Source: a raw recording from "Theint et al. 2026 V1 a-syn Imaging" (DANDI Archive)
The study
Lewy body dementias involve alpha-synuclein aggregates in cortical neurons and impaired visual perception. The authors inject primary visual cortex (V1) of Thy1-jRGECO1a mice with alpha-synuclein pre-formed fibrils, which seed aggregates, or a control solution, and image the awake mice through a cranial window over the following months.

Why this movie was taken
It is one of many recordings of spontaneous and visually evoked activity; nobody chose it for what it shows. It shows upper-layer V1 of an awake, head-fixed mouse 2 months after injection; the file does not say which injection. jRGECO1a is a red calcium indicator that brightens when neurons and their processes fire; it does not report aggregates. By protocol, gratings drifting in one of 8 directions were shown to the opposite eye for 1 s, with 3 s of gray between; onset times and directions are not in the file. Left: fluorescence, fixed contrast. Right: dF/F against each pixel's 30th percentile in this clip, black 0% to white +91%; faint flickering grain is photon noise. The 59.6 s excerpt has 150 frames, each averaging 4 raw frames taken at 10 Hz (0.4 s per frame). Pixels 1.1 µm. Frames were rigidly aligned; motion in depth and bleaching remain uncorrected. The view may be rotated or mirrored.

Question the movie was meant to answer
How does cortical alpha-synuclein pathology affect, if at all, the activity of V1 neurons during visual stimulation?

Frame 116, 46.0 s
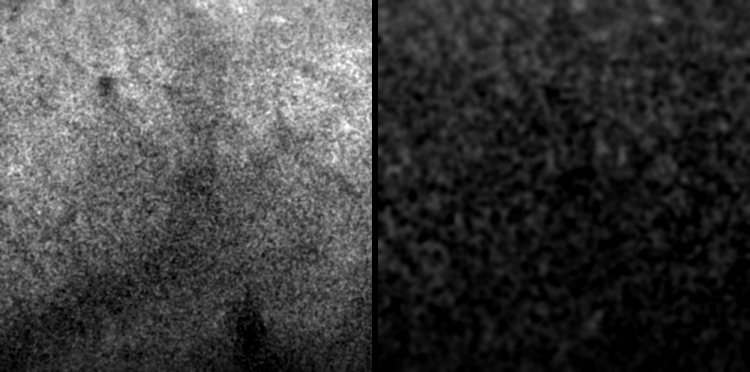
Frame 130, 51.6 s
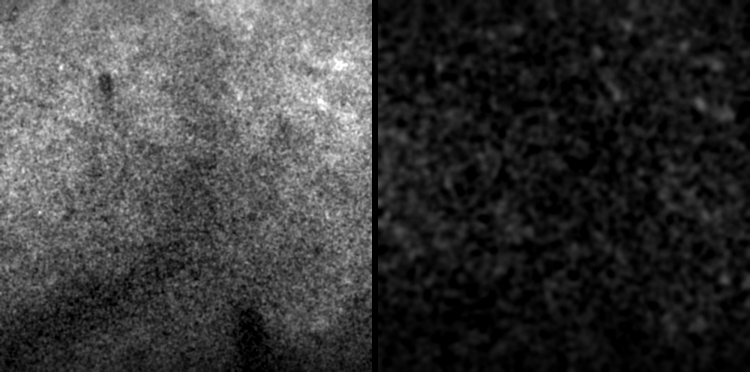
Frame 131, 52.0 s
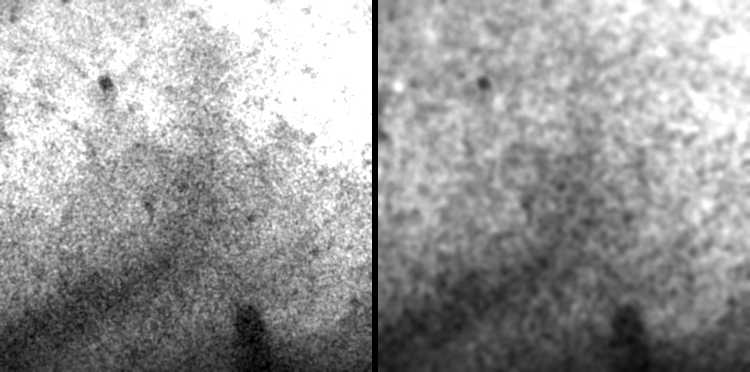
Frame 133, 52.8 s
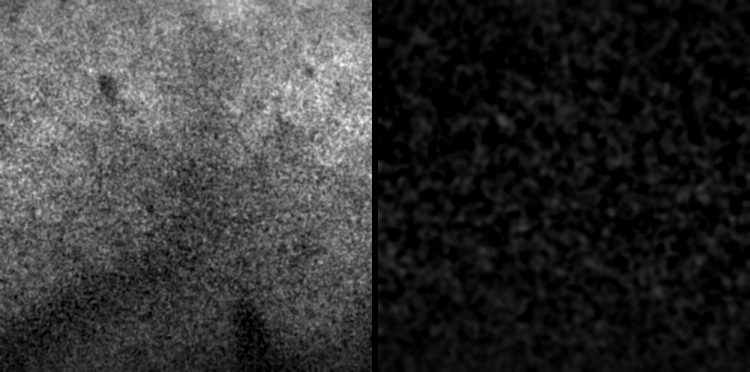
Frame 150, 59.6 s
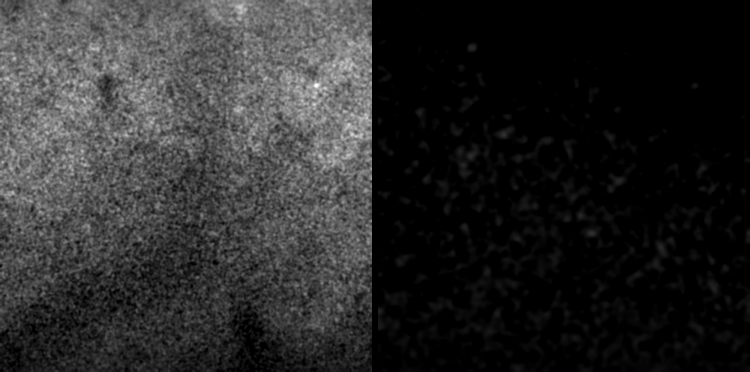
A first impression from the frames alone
Single field-wide flash, about twice any earlier peak, ending within one frame. Seen: dF/F goes from near 6% to roughly 50-70% in one frame, holds for two frames (52.0-52.4 s), then falls to within a few percent of baseline at 52.8 s. It follows a dip (50.8 s) and a small off-cycle rise (51.2 s), and begins slightly before a grating response was due. Known from my notes: a similar sequence occurs in a second recording of this mouse, and epileptiform flashes occur in some other calcium-sensor lines. Inference: a hypersynchronous network burst, or a startle or running surge, is more likely than vision alone. If it is a discharge, it could come from the indicator line or from seeded pathology; the injection is not identified. The lower dF/F in vessel shadows does not rule out an optical change, because an uncorrected detector offset would lower dF/F in dim tissue even for a uniform gain.

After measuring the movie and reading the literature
One brief field-wide flash in visual cortex
Once in one minute, an entire patch of a mouse's visual cortex became about half again as bright for under a second and then dimmed, probably because most of its nerve fibres were active together, but nothing in the file tests whether a movement, a startle, an abnormal discharge or an optical change caused it.

The cause of this flash cannot be tested from the file: there is no behaviour, field potential, reference channel, stimulus time or injection identity. What follows concerns one event in one of six movies.

For under a second the whole patch of visual cortex brightened. The field mean went from +6% to +56 and +57% for two frames, then to +3%; no other frame exceeds +28%. The right panel, barely clipped, agrees with medians near 55%. The first reader's observation stands. It missed a following dip to -16% lasting seconds, part of which belongs to a decline already under way.

The tissue did not shift sideways, and bright tissue gained far more than dim, excluding an added light leak. A detector-gain jump should have raised noise variance about 2.3-fold; it rose 1.25-1.56-fold. A laser-power rise or depth movement stays open at about 20%, because the detector offset is uncertain and the noise test departs from expectation in the darkest and brightest bins. Averaging and excerpting cannot have made the event, but hide its true duration and session rate.

Its dependence on base brightness is like that of ordinary bright frames, and ordinary fluctuations include a 4 s rhythm matching the stimulus. Against this, its finer spatial residuals do not match those frames. A right-to-left difference between the two frames is partly, not wholly, what scan timing predicts, and the scan axis is not settled across movies.

Vision alone is unlikely: it starts about 0.8 s before the usual response peak. A movement or arousal surge is my leading guess at about 45%. V1 depolarizes then hyperpolarizes around running onset, neuropil is coherent over at least 200 µm, and Thy1-jRGECO1a is fast enough for the drop. None of this shows that the mouse moved. A weaker event in another recording of this mouse builds up first and coincides with a visual response; the strict repeat count is 0 of 5.

An interictal-like discharge has about 25%. V1 events under picrotoxin last a median 0.5 s, and flashes in some GCaMP6 lines appear in two-photon field means, the nearest precedent. Both recur several times a minute; here there is one. Duration does not separate the options. Running would not settle it, since epileptiform events also come with running.

No link to alpha-synuclein can be drawn, and the source paper could not be opened. Seen: a brief field-wide brightening and a dip, not leak, gain step or lateral jump. Inferred: that it is neural. Untested: its trigger. The next step is counting such events across sessions against treatment and behaviour.

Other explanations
1. Hypersynchronous, interictal-like discharge, about 25%. For: twice background, brief, ahead of the usual response, followed by low signal; picrotoxin V1 interictal events last a median 0.5 s. A near-impulse with a realistic decay (0.20 s time constant) fits the columns with rmse 4.06; a 0.59 s box fits better (3.18) but only with a 0.06 s decay, faster than published for these lines, so duration does not exclude it. Against: one event in this minute, versus 0.1-0.5 Hz or 13 per minute. 
2. Laser-power change or depth motion, about 20%. A two-photon power rise of about 23% would give this size. Against: dim tissue rises less (28-37% v 52-55%), but an unsubtracted offset would do the same. In dim bins (72-100 units) variance rises 1.25-1.40, below 1.5; the brightest bin is low too (1.25), so undecided. The field has little texture to test depth. 
3. Gain step, light leak or lateral jump, under 3%. 
4. Grating response alone, about 5%: early by 0.8 s and twice the largest other peak. 
5. Fibril pathology as cause: untestable here, under 10%. 
6. Spread from right to left, about 8%: scan timing explains part only.

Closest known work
NEAREST: PMC5604087 (opened). Epileptiform flashes in GCaMP6 lines, visible in the two-photon field mean including neuropil. Same: large, brief, field-wide. Differs: recurrent at 0.1-0.5 Hz, typically absent or weak in visual cortex, confirmed by LFP; Thy1-GCaMP6s GP4.3 0/2; jRGECO1a not listed in passages read. Left as new: only one unexplained flash in one Thy1-jRGECO1a mouse, without LFP. 
PMC5550430 (opened). Picrotoxin interictal events in awake V1, median 0.5 s, near-synchronous at start; epileptiform activity typically came with running and dilation. Differs: drug-induced, frequent, orders of magnitude above visual responses. 
PMC5883328 (opened). Running onset depolarizes then hyperpolarizes V1. Differs: voltage imaging, measured running. 
PMC5519560 (opened). V1 neuropil is visually driven and coherent over at least 200 µm. Differs: no isolated flash. 
PMC6181368 (opened). Thy1-jRGECO1a kinetics; my search terms returned no seizure passage. 
PMC8643497 (opened). Striatal fibril seeding raises activity and whisking-related correlation in S1 at nine months; no field-wide flash. 
PMC10089924 (opened). Arousal-driven visual-cortex activity then decrease; notes vascular dimming. 
PMC10809036 (opened). Drug-induced pre-ictal spikes in jRGECO1a averages. 
PMC5955878 (opened). V1 neuropil suppressed in absence seizures: opposite sign.

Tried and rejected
Lateral jump, light leak, gain step: rejected. In ordinary bright-dim pairs the noise measure follows the mean in the middle bins, failing in the darkest (1.44 v 1.09, clipped) and loosely below 80 units (1.26 v 1.15). 
Spread: 132 minus 131 has a half-to-half difference of -8.6 points, against at most 3.9 in 21 ordinary bright pairs. In ordinary frames of this movie the right-left difference tracks rate of change (0.063 +- 0.013; slow-axis-along-columns predicts 0.0625), predicting about -5.8. Against this: by frame it predicts about +2.9 and -3.0, seen +8.3 and -0.3, so a static difference or real structure is also needed; other movies give -0.017 to 0.125, and one (rec_16235978) gives 0.003 +- 0.020. Line noise did not identify the axis. So spread is reduced, not excluded. 
Duration by column timing: undecided. 
Cell-scale recruitment: no reproducible residual at 1.5-3 px; the hot-spot count is invalid in 131-132 because of clipping. 
Undershoot as distinctive: weakened by the decline. 
Processing: averaging four raw frames and 0.4 s bins cannot create a 50% rise, but hide whether it was one or several raw frames. The 30th-percentile baseline and contrast scale the number, not the event; the left-panel mean shows it too. The excerpt covers 600 of 1500 raw frames, so 1 per minute is not a session rate.

